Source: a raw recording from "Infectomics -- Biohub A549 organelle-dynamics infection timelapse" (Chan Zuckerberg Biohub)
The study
The archive collects 3D timelapses of live A549 human lung adenocarcinoma cells carrying fluorescent reporters, with or without flavivirus, on a microscope combining light-sheet fluorescence and label-free imaging. For this marker, 45 fields received dengue virus and 9 were uninfected controls.

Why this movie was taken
It is one field of many from a systematic collection, not chosen for what it shows, and may be uneventful. Cells in well B1 received dengue virus at MOI 5. Left panel: fluorescence, green = G3BP1 (cytosolic; gathers in stress granules), magenta = pAL40, a viral infection reporter. The record does not describe how pAL40 works; from general knowledge, flavivirus sensors of this kind are anchored in the endoplasmic reticulum and move into the nucleus once cut by the viral protease. Right panel: label-free phase of the same field, one plane. 67 frames, 30 min apart, from 5 h to 38 h after infection (first frame taken from the archive's 'hours post perturbation'); 0.227 µm per pixel. Fluorescence is a projection that may not span the full cell depth, shown at fixed contrast with gamma 0.7; the brightest parts can saturate. Bleaching, drift and focus are uncorrected.

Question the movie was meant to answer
Do the distributions of G3BP1 and the infection reporter, and the cells' appearance, change over time after dengue virus is added, and if so when and in which cells?

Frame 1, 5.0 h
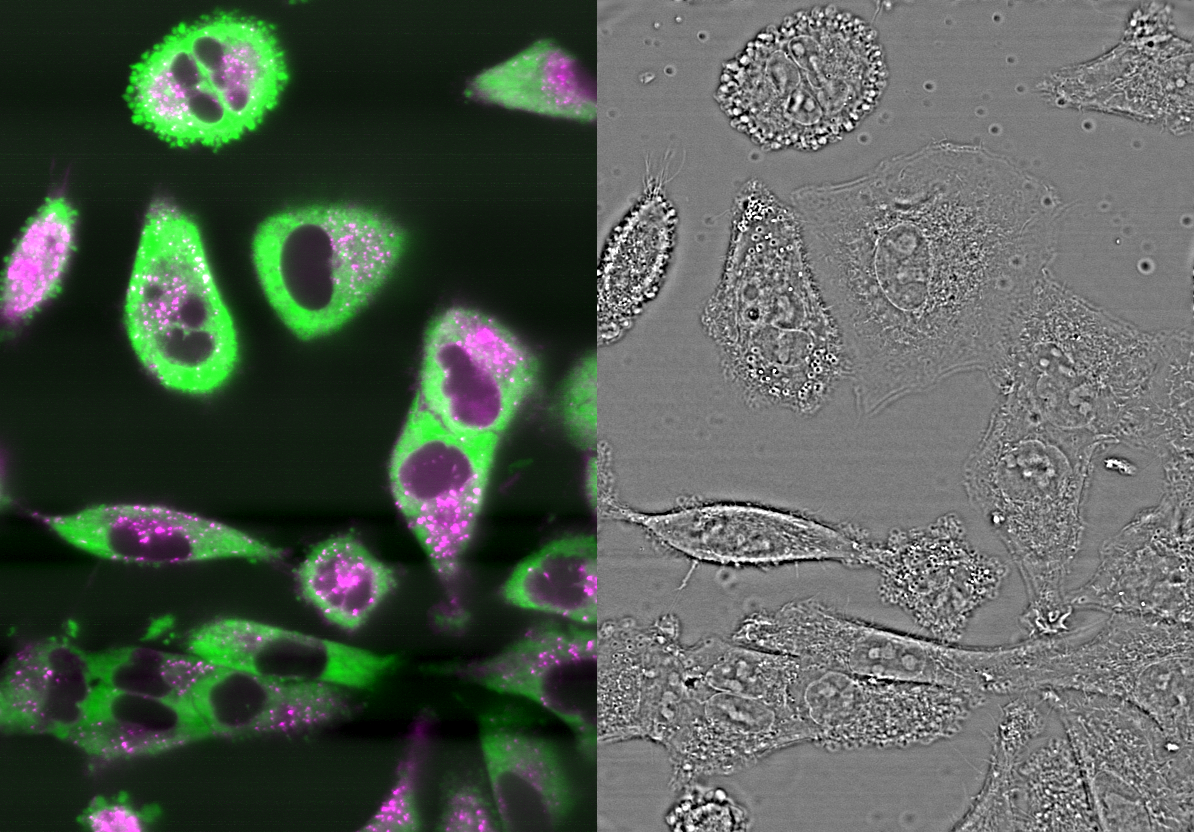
These A549 lung epithelial cells carry two reporters that follow opposite sides of an infection. G3BP1 is a cytosolic RNA-binding protein: when translation stalls, it condenses with untranslated mRNA into stress granules. pAL40 reports the virus, probably by leaving the ER for the nucleus once the dengue protease NS2B-NS3 cuts it. In other work, dengue enters by endocytosis, translates its genome on the ER and builds replication compartments there, often while suppressing stress granules. The experiment asks which cells become infected, when, and whether G3BP1 responds.

At 5 h, infection has probably got no further than entry and early translation. G3BP1 is smooth through the cytoplasm and excluded from nuclei, with no clear stress granules, so no translation arrest is evident. pAL40 sits mostly in bright puncta clustered beside the nucleus; these look more like Golgi or endolysosomal compartments than an ER network, and may be reporter being turned over. Most nuclei are dark, but the touching pair at centre right has a faint nuclear haze. That early, it may be baseline leakage or out-of-focus signal rather than cleavage.

The cells already differ: one is spread thin with a broad lamella, while several are rounded and blebbed, including one with several nuclei or lobes, so some stress or death may precede viral damage.

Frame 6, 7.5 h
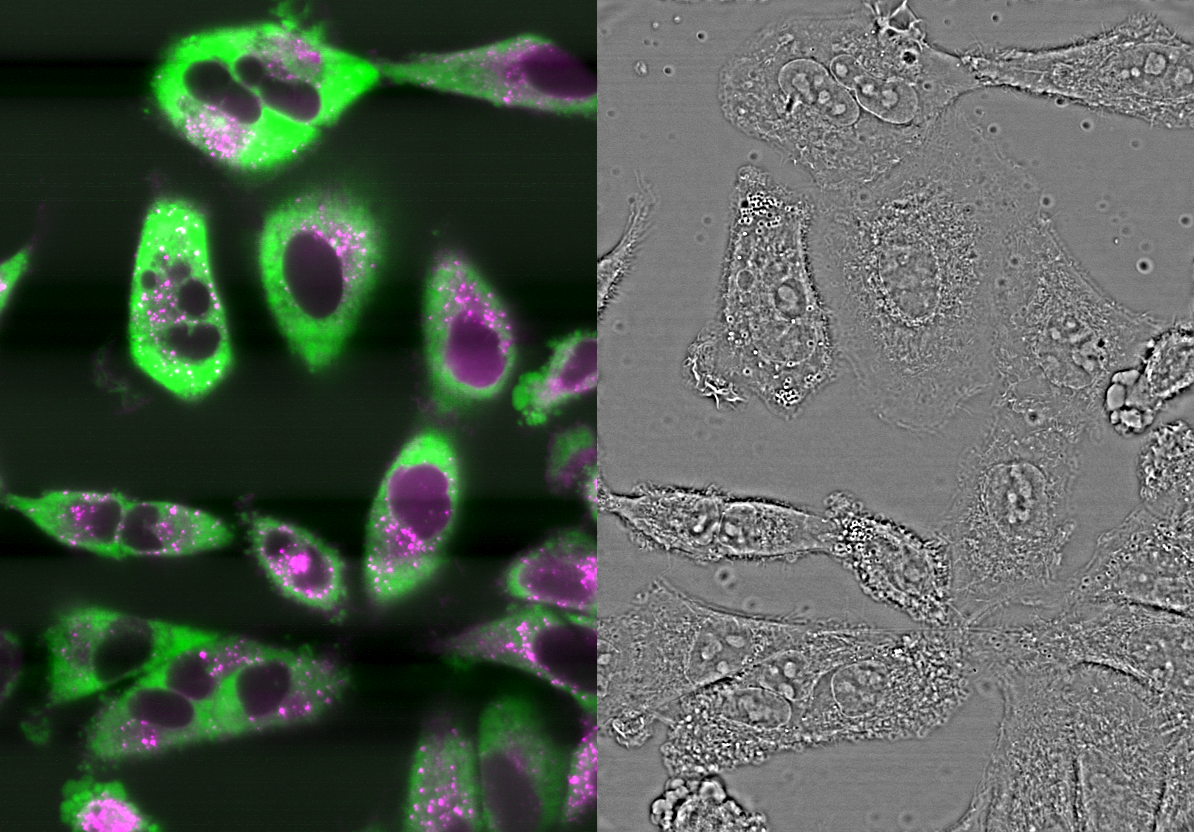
The culture is still growing and moving, with no clear sign yet that dengue has halted the cell cycle or translation. The spindle-shaped cell at left rounds up by 5.5 h, and its G3BP1-free nucleus disappears as the envelope breaks down. By 6 h it has become two small round daughters, which flatten side by side by 6.5 h, their nuclei again excluding G3BP1.

The upper blebbed cell with several nuclear lobes loses its blebs and spreads between 6.5 and 7.5 h, so its rounded state was reversible, not the early death I suggested. Its two lobed nuclei, each with its own cluster of pAL40 puncta, suggest two closely joined sister cells.

The hazy-nucleus pair draws apart while their lobed nuclei become smoother, which fits sister cells leaving a recent division. Their nuclear pAL40 has not risen: it falls by about a third in the upper cell and holds in the lower. Out-of-focus light from nearby puncta, baseline leakage or reporter trapped at mitosis are therefore likelier than progressing cleavage.

Puncta carrying both signals become more evident in the vesicle-filled cell beside the spread one, which also has several nuclei; these are probably vesicles, though small stress granules cannot be excluded.

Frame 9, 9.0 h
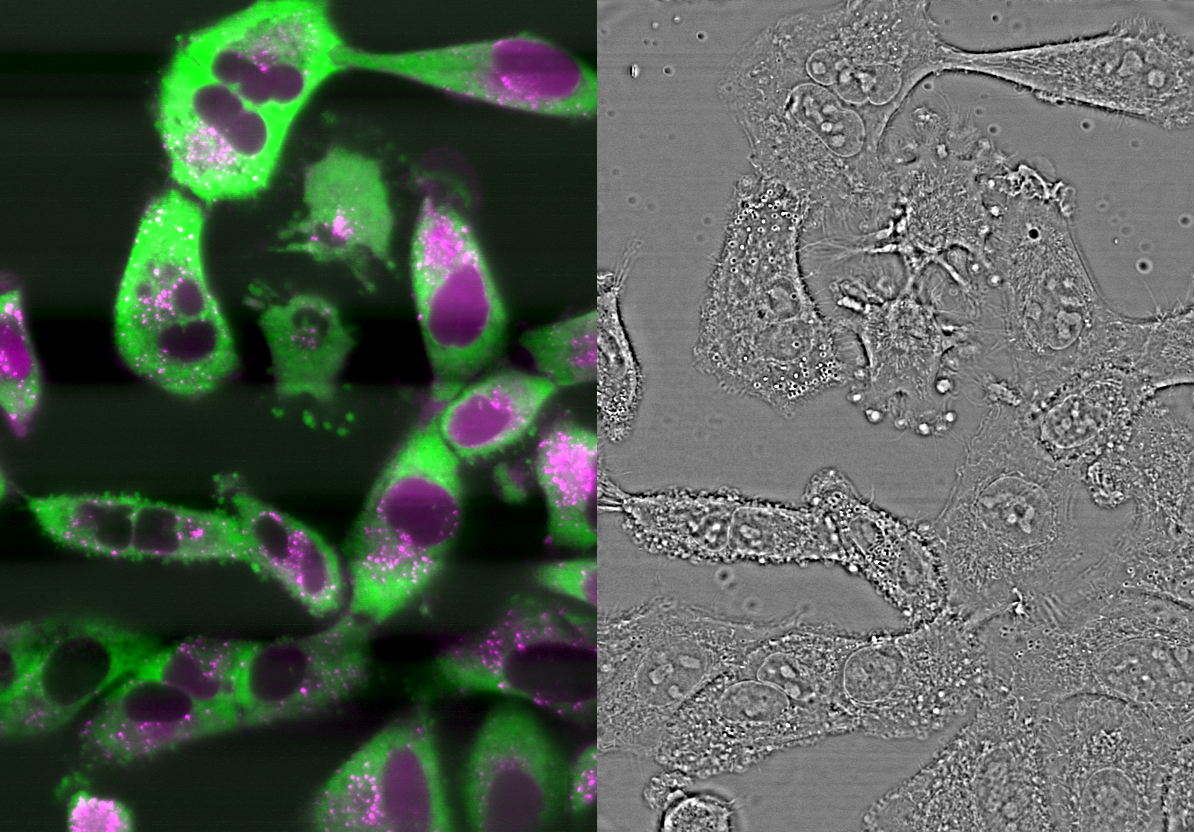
The spread cell, whose nucleus had been among the darkest for pAL40, appears to enter mitosis and divide. At 8.0 h its nucleus still excludes G3BP1. By 8.5 h the envelope has broken down, letting G3BP1 fill the cell evenly, and the lamella has withdrawn to leave retraction fibres. By 9.0 h two separate bodies with blebs at their edges occupy its place. Most pAL40 puncta lie in one daughter, as expected if the compartment was partitioned unevenly. G3BP1 forms no obvious granules, and neither daughter yet shows clear nuclear pAL40; if it appears once they spread, mitotic trapping gains support.

The neighbouring member of the hazy pair gains nuclear pAL40 without dividing, which favours ongoing cleavage. But the cell is also narrowing and its puncta are clustering, so greater thickness could contribute.

The small cell beside it sheds its blebs and spreads, again showing recovery, with pAL40 already in its nucleus.

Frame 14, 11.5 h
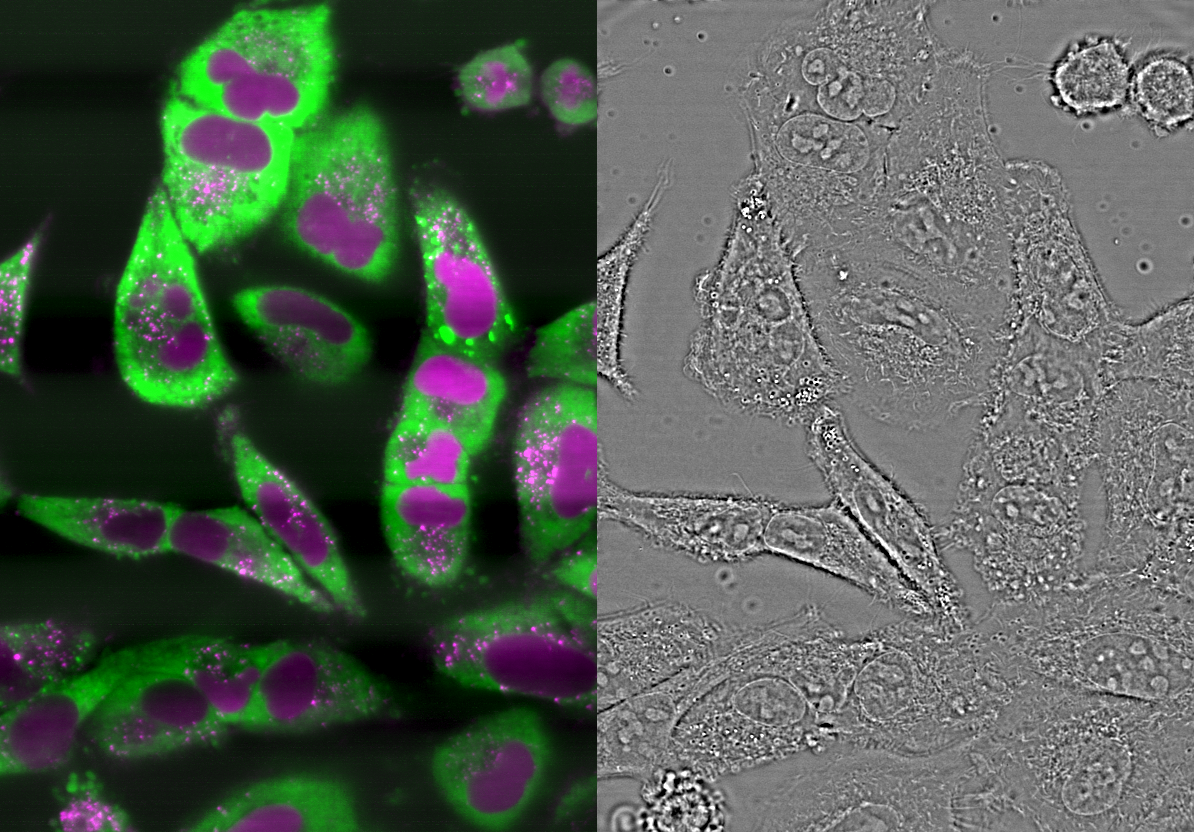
One cell has now mounted a clear stress-granule response: the elongated neighbour that gained nuclear pAL40 without dividing. Its nuclear pAL40 keeps rising through 10.5 h. At 11.0 h, G3BP1 condenses into many small granules lacking pAL40, and by 11.5 h these are fewer and larger, with the surrounding cytoplasm depleted, as expected when granules fuse. Viral double-stranded RNA probably activated PKR, which phosphorylates eIF2α and stalls translation, though another stress is possible. Neighbours with similarly bright nuclei keep G3BP1 mostly diffuse, so nuclear reporter alone does not predict granules.

The spread cell's daughters re-form dark nuclei by 9.5 h, then slowly gain pAL40, which argues against trapping at mitosis. Non-dividing cells, including the formerly blebbed pair and the vesicle-filled multinucleate cell, brighten too, suggesting widespread cleavage. Uninfected wells keep their nuclei dark through these hours, which argues against a baseline rise.

Division continues: the elongated cell's probable sister, its nucleus pAL40-positive, loses its nuclear boundary at 10.5 h, and its two daughters' nuclei are bright by 11.5 h, probably by re-importing already cleaved reporter.

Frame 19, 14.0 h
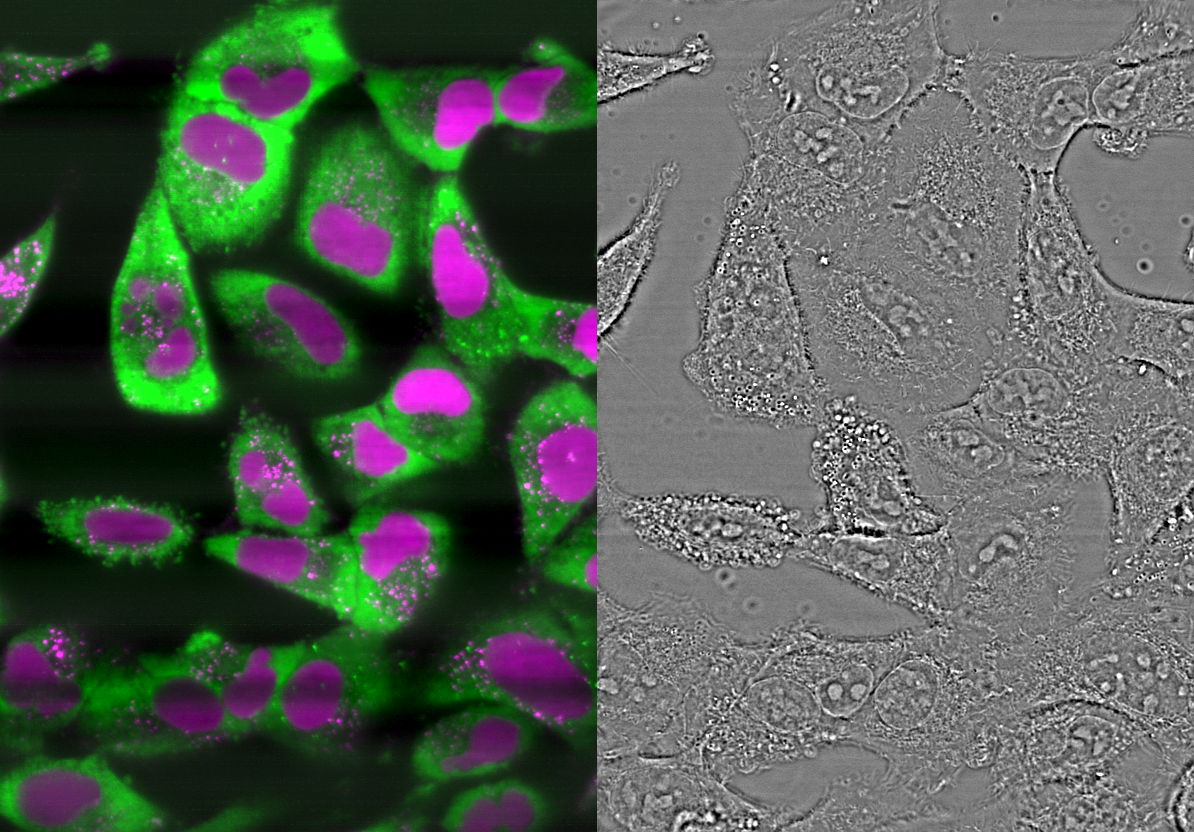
The stress-granule response in the elongated cell is reversible. Its G3BP1 granules dwindle to a few by 12.0 h and one obvious granule at 12.5 h, then are gone by 13.0 h, with G3BP1 evenly distributed again. Nuclear pAL40 stays bright throughout, so the cell has not lost its infection signal. By 14.0 h many small G3BP1 granules appear at the end where it now touches a neighbour, although the border between the two is hard to place. In hepatitis C virus infection, granules assemble and disassemble in cycles as eIF2α is phosphorylated and GADD34 with PP1 reverses it [PMC4996823]; a similar feedback probably explains this second round. Dengue-infected liver cells in other work formed no granules [PMC5225315], so viral suppression could also have dissolved the first.

Nuclear pAL40 keeps rising in most neighbours, including the slow-gaining daughters of the spread cell, without clear granules. Division persists too: a lower cell rounds at 12.5 h and splits by 13.0 h. The spindle cell's two daughters move apart, and the left one contracts and becomes vesicle-rich or blebbed, which may be stress, but such shapes have reversed before.

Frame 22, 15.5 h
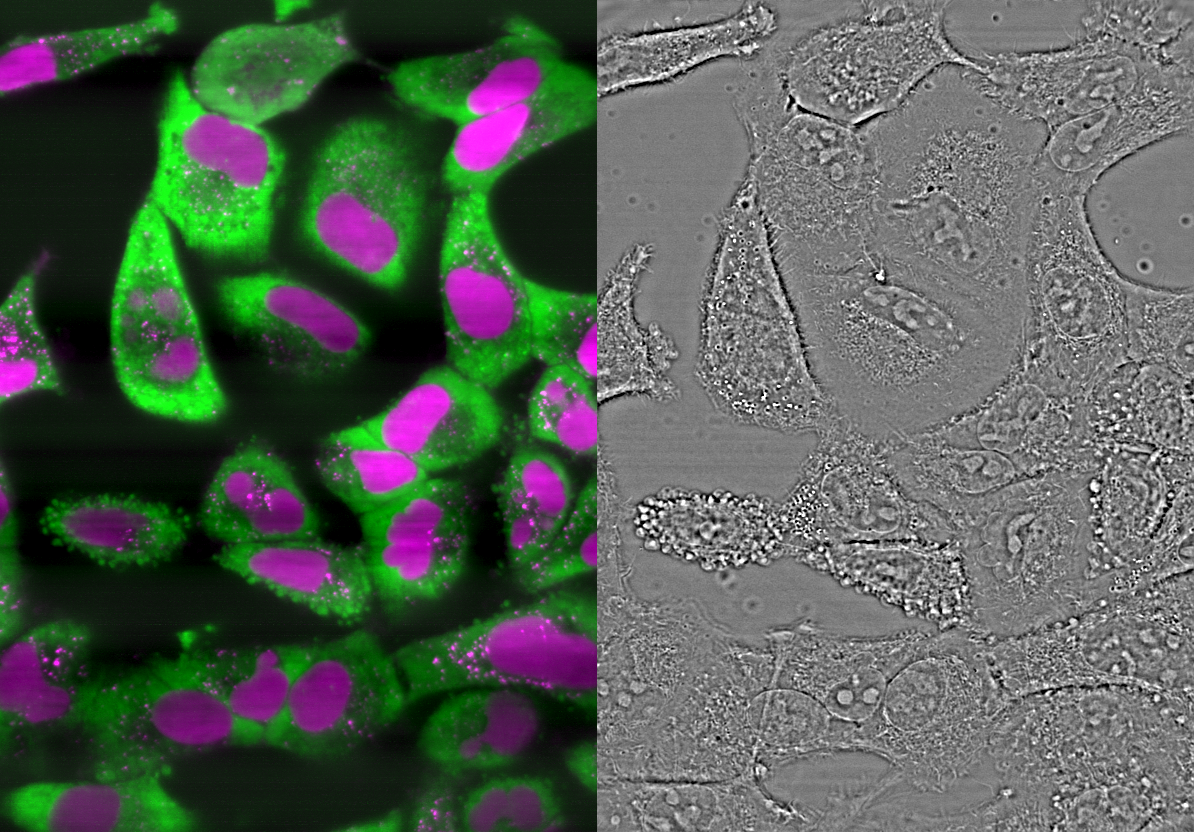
The second stress-granule round in the elongated cell is resolving like the first. Its many small G3BP1 granules give way to a few larger ones near the contact by 14.5 h, then one obvious granule at 15.0 h and only faint specks by 15.5 h. This fits fusion followed by dissolution as translation restarts, probably through eIF2α dephosphorylation. Its nuclear pAL40 persists, about a fifth dimmer than at 14.0 h as the cell and nucleus broaden, so flattening is likelier than lost reporter.

High nuclear pAL40 still does not stop division. A strongly positive cell at the right edge is round by 14.5 h, its nuclear signal spread through the cell while pAL40 puncta remain distinct. By 15.0 h two daughters have pAL40 back in their nuclei, supporting rapid re-import of soluble, already cleaved reporter. The upper member of the formerly blebbed pair loses its nuclear boundary at 15.5 h, probably entering mitosis while its partner does not.

Blebbing intensifies in the contracted spindle daughter and spreads to its sister, while the vesicle-rich cell beside them flattens, so this stress is not uniformly progressive.

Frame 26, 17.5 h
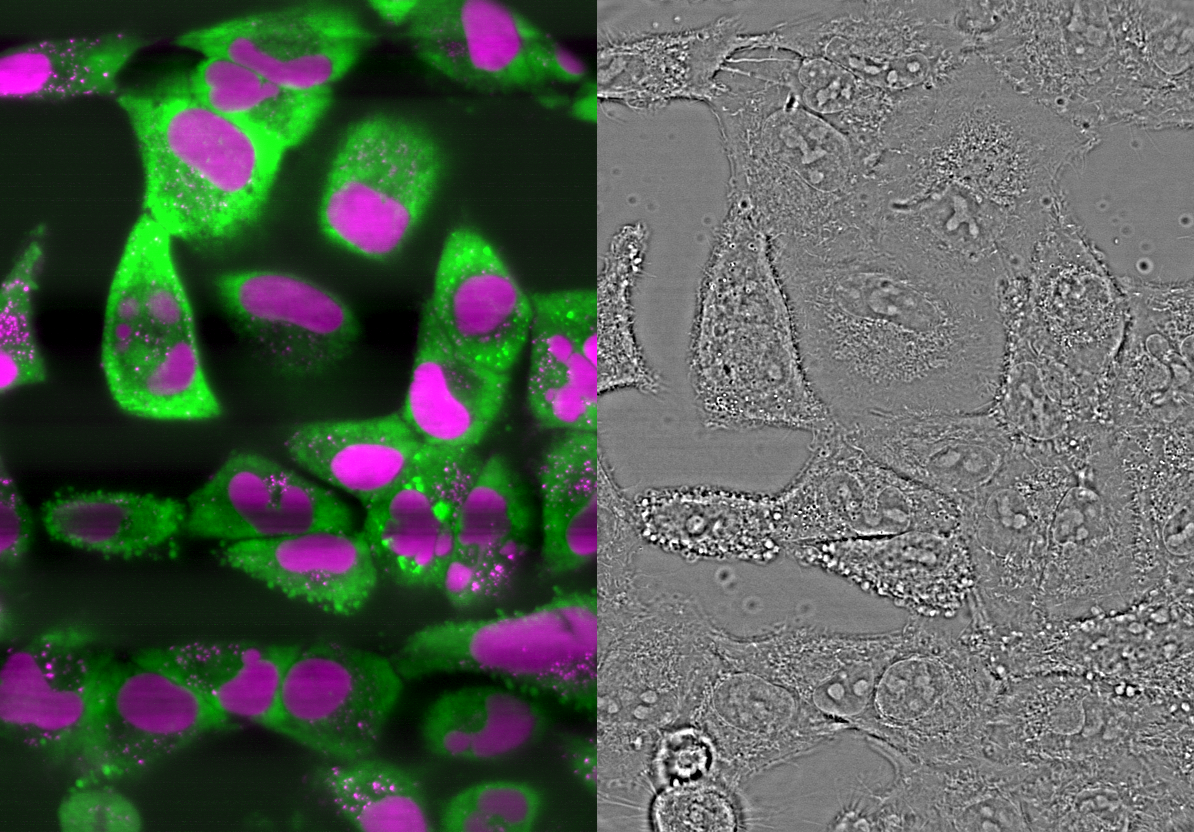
Stress granules now appear in new cells and return a third time in the elongated one. In the lobed-nucleus cell beside the lower blebbing spindle daughter, G3BP1 condenses into many small granules by 16.0 h, which become fewer and larger by 16.5 to 17.0 h and persist at 17.5 h. This repeats the coarsening seen earlier, probably by fusion as translation stays blocked. A neighbour touching the elongated cell on its right also carries granules by 17.0 h. At 17.5 h, fine granules appear below the nucleus of the elongated cell itself, now tapered, about two hours after its second round cleared; a negative feedback on eIF2α that repeatedly overshoots could produce such cycles. Several brighter nuclei nearby belong to cells with diffuse G3BP1, so reporter level still does not predict granules.

The upper member of the formerly blebbed pair was indeed in mitosis: it is round at 16.0 h, and by 16.5 h its two daughters have nuclei that contain pAL40 and brighten further by 17.5 h, consistent with re-import. Another pAL40-positive cell, at lower left, rounds and loses its nuclear boundary at 17.5 h, probably entering mitosis. Blebbing in the left spindle daughter persists without visible lysis.

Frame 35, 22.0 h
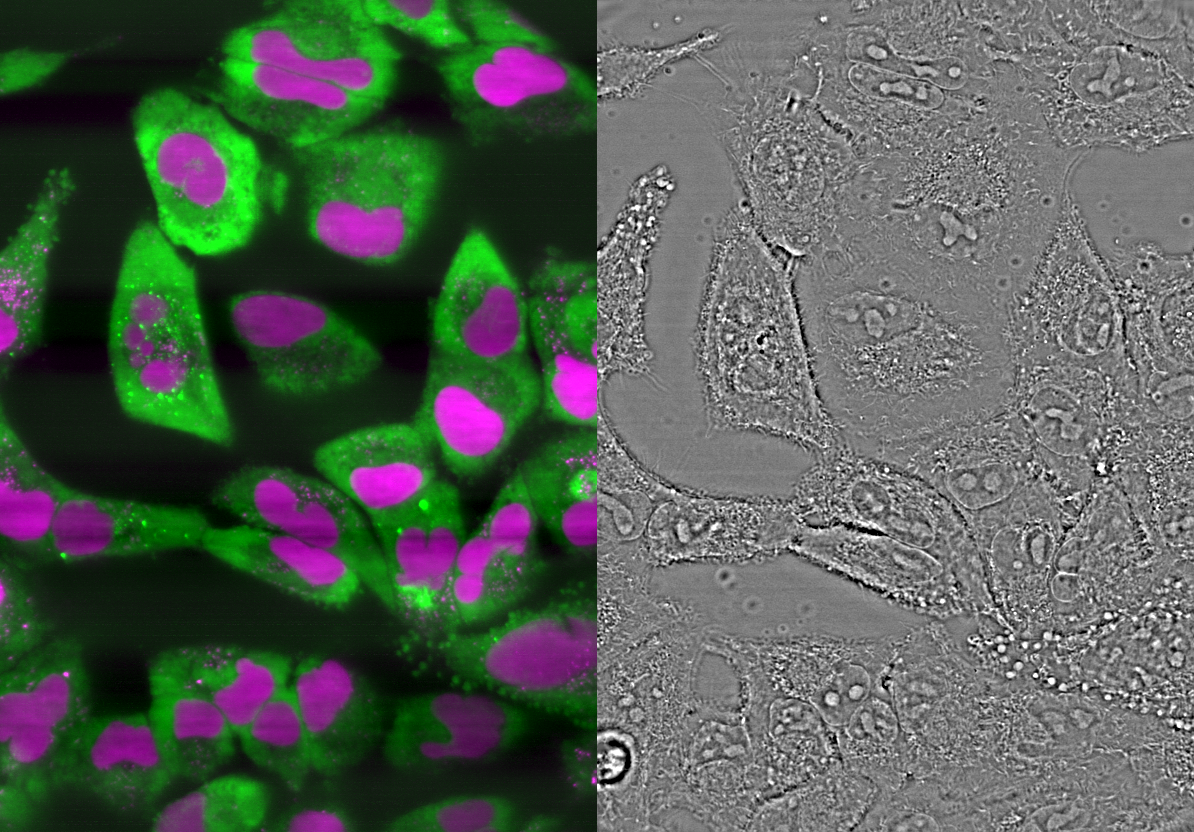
Stress granules remain asynchronous, with different cells entering and leaving the response. The elongated cell's third round lasts barely one frame and is largely gone by 18.0 h. In its lobed-nucleus neighbour below, the large granules dwindle and a G3BP1-rich patch settles beside the nucleus from about 19.5–20.0 h. Small granules become obvious at 20.5 h in the vesicle-filled multinucleate cell, more than doubling by 21.5 h and persisting, and also in the left spindle daughter. Neither has notably bright nuclear pAL40, which again separates reporter level from granule formation; PKR activation and eIF2α phosphorylation probably differ between cells.

Nuclei also change shape: the upper flat cell's becomes kidney-shaped by 18.5–19.0 h with no patch evident, while the elongated cell's is notched around a small G3BP1 spot by 20.5–21.0 h.

The left spindle daughter sheds its blebs by 19.0 h and extends to touch its sister, so prolonged blebbing was also recoverable. Division continues in the lower group: one cell is in mitosis at 19.0 h and another at 20.0 h, and by 20.5 h both sites hold daughters with nuclear pAL40.

Cytoplasmic pAL40 puncta thin out in several cells while nuclear signal remains, perhaps through reporter turnover, though focus or bleaching could contribute.

